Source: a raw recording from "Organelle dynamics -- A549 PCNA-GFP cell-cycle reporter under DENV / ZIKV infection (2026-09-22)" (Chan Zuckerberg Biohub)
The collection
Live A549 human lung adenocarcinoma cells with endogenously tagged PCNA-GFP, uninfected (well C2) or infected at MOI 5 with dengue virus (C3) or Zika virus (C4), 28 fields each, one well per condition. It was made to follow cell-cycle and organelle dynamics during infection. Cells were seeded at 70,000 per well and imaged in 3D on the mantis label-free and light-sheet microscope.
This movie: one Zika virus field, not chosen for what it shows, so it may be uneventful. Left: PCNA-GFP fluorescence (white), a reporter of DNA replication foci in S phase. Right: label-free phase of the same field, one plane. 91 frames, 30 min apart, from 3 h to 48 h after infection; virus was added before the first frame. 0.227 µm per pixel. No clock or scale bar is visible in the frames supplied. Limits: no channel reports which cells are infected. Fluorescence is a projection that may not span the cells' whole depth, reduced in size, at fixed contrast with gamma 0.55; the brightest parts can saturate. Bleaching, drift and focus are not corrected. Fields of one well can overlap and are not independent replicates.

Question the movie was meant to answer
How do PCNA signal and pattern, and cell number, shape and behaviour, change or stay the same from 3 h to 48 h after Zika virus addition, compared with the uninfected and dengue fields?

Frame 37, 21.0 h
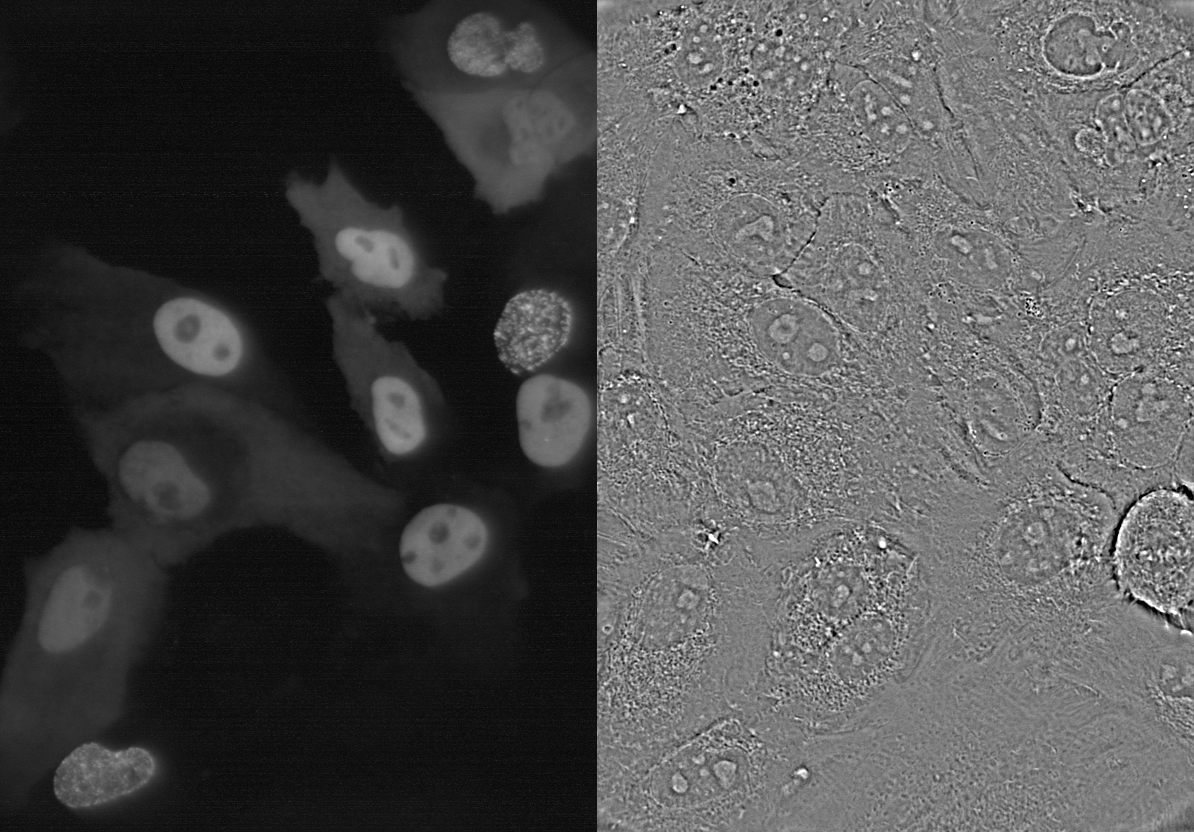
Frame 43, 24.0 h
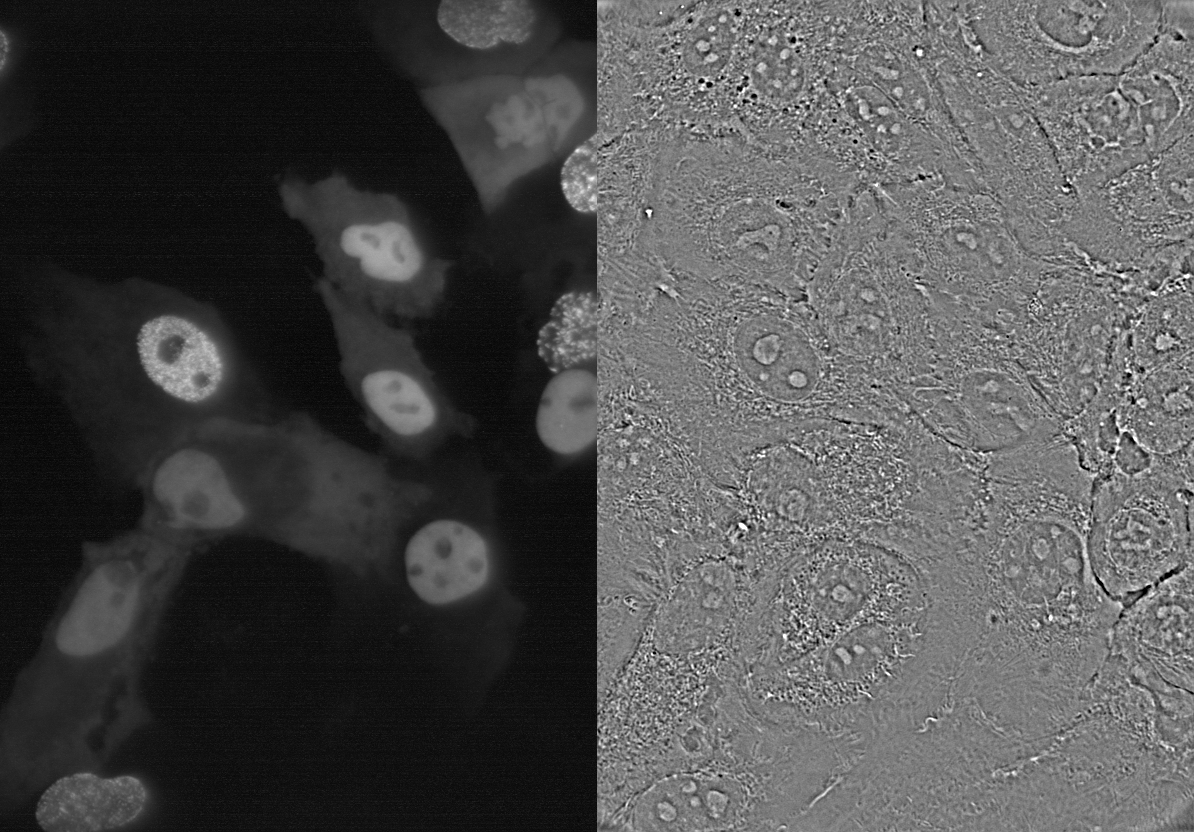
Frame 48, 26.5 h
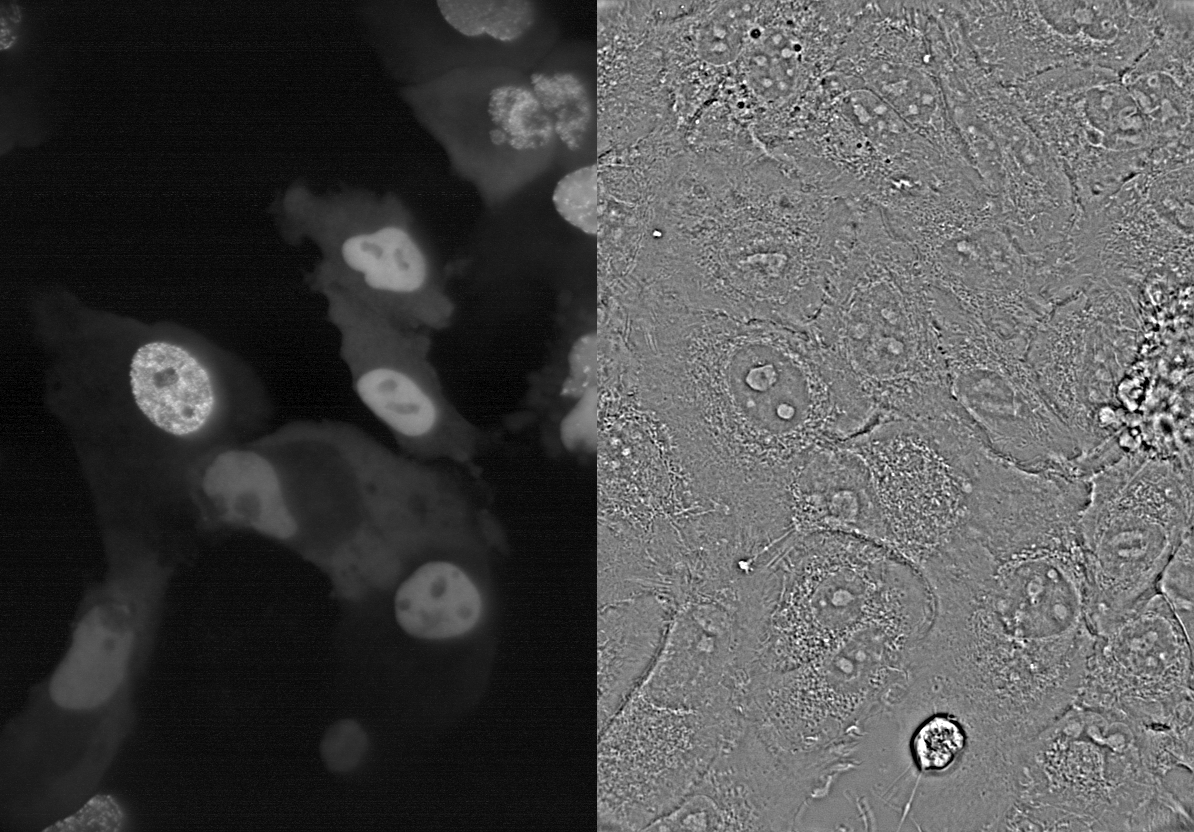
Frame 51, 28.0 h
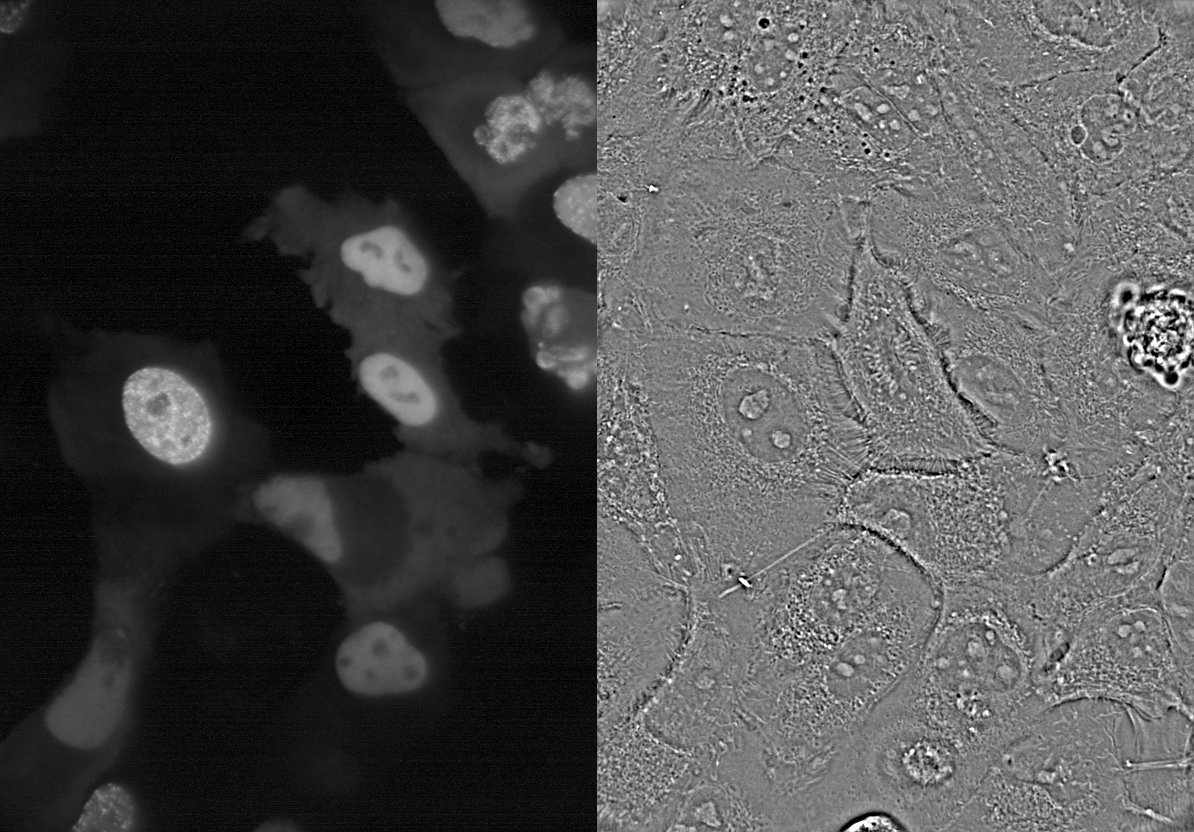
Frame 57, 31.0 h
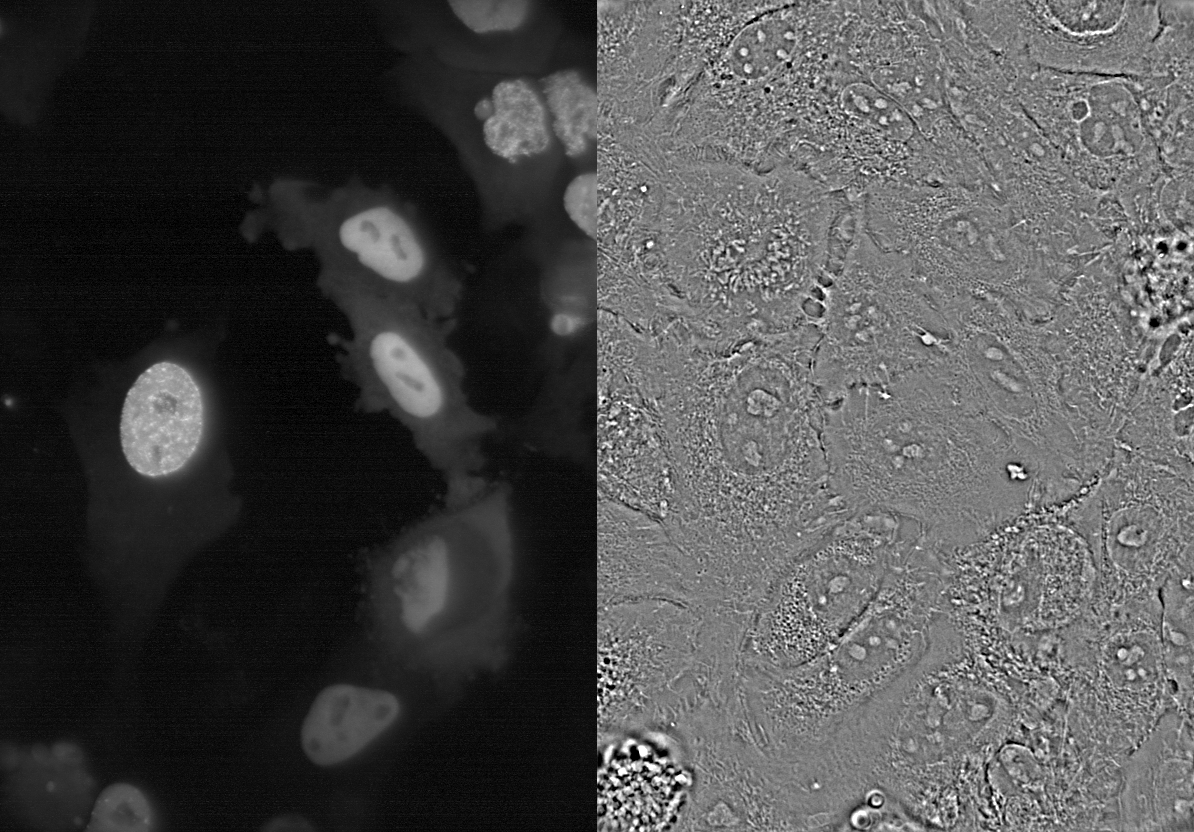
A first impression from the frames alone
PCNA-poor perinuclear zone persists about 12 h while the nucleus bends into a crescent. Seen: a rounded zone of cytoplasm excludes PCNA from about 18.5 h, moves with the cell and sits in the nuclear hollow to 31 h. Phase there looks granular rather than a clear fluid vacuole. Inference: an organelle mass or Zika-remodelled ER presses on the nucleus. Established: Zika reorganises perinuclear ER and cytoskeleton in other cells. The zone appears just after mitosis, when organelles regroup anyway, so a viral cause is unproven.

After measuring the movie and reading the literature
PCNA-poor mass beside nucleus, possibly Zika factory
In the Zika well, one of two newly divided sister cells carries a grainy, PCNA-poor region beside its nucleus for about 12 hours before it rounds up and blebs; this resembles the known Zika virus factory, but no viral marker was imaged and an uninfected cell shows a milder dim zone.

The deciding tests could not be run: there is no viral, ER or centrosome marker, no z-stack, and no blind count of all cells. What follows is one closely measured cell plus unblinded comparison.

The zone is there. In the Zika field a large PCNA-bright cell divides between 17.0 and 17.5 h, and 1 of its 2 daughters carries a dim region beside the new nucleus from 18.5 to about 31 h; by 32 h that cell has rounded and blebbed. In linear intensity, PCNA-GFP in the zone is 44-59% of that in distal cytoplasm. It follows the moving nucleus, is not saturated, and is densely granular in phase with no vacuole outline. Crowded organelles excluding soluble PCNA is the natural inference. Because the archive's projection may not span the cell's depth, thin cytoplasm could contribute.

The bending is only partly as described. The nucleus elongates (eccentricity about 0.8 to 0.9) and its area falls to 111-135 square micrometres. But solidity does not fall progressively, the face toward the zone is mostly flat, and much of the hollow is a nucleolus or notch on the opposite side, lying against a neighbour's edge at 27.5-28.5 h. Pressure from the zone is untested.

Similar zones recur by eye in at least 4 cells of Zika field C_4_0003, beside flattened or reniform nuclei, and in 1-2 weaker cells of C_4_0191. Against specificity, an uninfected cell in C_2_0126 has a milder one-sided dim zone, whose depth ratio at one frame (0.78) is close to that of a C_4_0003 cell (0.73-0.75). Some Zika-field discs were weak (0.63-0.88), and several PCNA-visible cells in the main field have no zone. The second uninfected field and the dengue field show none clearly. Cells were not counted and there is one well per condition, so no Zika excess is demonstrated. My automatic detector missed the known case and was discarded.

The best explanation, about 65%, is the known Zika replication compartment. In SNB19 cells 79% of infected cells have one large ER compartment beside the nucleus at 24 h, and the nucleus is typically distorted (PMC8699624). In A549 about 80% of Zika-infected cells have one-sided clusters at 24 h (PMC13288479); live ER imaging shows compartments rising from 16 h (PMC10754076). Onset at mitotic exit and the uninfected example keep ordinary organelle clustering alive, at about 23%.

The dataset has no paper. What may be new is small: following one such region from mitosis to blebbing by PCNA exclusion, unequal between two sisters. One division makes it a lead.

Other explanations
1. Ordinary organelle cluster (Golgi/ER/mitochondria), including post-mitotic regrouping, about 23%. For: appears at mitotic exit; uninfected daughters show a dimmer perinuclear ring (frames 78-82); an uninfected cell shows a one-sided dim zone (frames 78-84). Against: the main cell's zone is deeper (0.44-0.59) and lasts 12 h; but no matched uninfected cell was followed for as long with the same valid measure (one valid uninfected disc ratio, 1.03).
2. Aggresome or stress mass unrelated to virus, about 5%. For: large lobed mother nucleus, the cell later blebs. Against: similar look in other Zika cells. An aggresome-like response is itself reported as part of the Zika cluster in A549 (PMC13288479), so this overlaps the main reading.
3. Overlying cell, thin cytoplasm or limited projection depth, about 6%. Against: moves with the nucleus for 12 h, no second cell outline in phase; one phase plane cannot exclude it.
4. Fluid vacuole, about 1%. Against: granular phase; true vacuoles in C_4_0003 frames 72-84 are sharply outlined and near-black.
5. For the nuclear shape alone: a neighbour's edge at frames 50-52, pre-death shrinkage, or irregular nuclei, which are common in uninfected C_2_0126. These are as well supported as pressure from the zone.

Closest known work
Nearest: PMC8699624 (opened, passages), Zika viroplasm in SNB19 cells. Same: one large compartment beside the nucleus by 24 h, nucleus typically distorted, toroidal or spherical. Differs: fixed ER/viral stains plus short live microtubule imaging; in the passages read, no PCNA exclusion and no single cell followed from mitosis to death. That following of one cell is all that is left as possibly new.
PMC13288479 (opened): Zika in A549, about 80% asymmetric replication clusters at 24 h, ER and vimentin cage. Same cell line and timing. Differs: fixed immunofluorescence; no nuclear indentation in passages read.
PMC10754076 (opened): live ER imaging in HeLa, compartments of 50-300 square micrometres, rising from 16 h. Differs: labelled ER, no nuclear bending or post-mitotic onset in passages read.
PMC13517270 (opened): NS3 alone drives a similar compartment. Differs: transfected, fixed cells.
PMC12968617 and PMC8435300 (not opened, search openings only): vimentin cage; electron tomography of viral factories.

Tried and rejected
Automatic search for enclosed PCNA-poor zones in six movies (a first version, a check, gave no output): it missed the known zone and mostly picked gaps between cells, so its counts (3, 23 and 7 detections in Zika, 3 and 0 uninfected, 0 dengue) are not evidence for a Zika excess. A few hits are real perinuclear zones by eye, including one uninfected cell. Zone areas from a check rejected: outlines leak into background. A check discs at other6 frame 91 and other7 frame 84 invalid (reference off the cell); other7 frame 80 invalid (zone disc between nuclei); other4 frames 48 and 58 biased toward 1 (reference near the edge). Solidity rejected as an indentation score: a peripheral nucleolus dominates it.

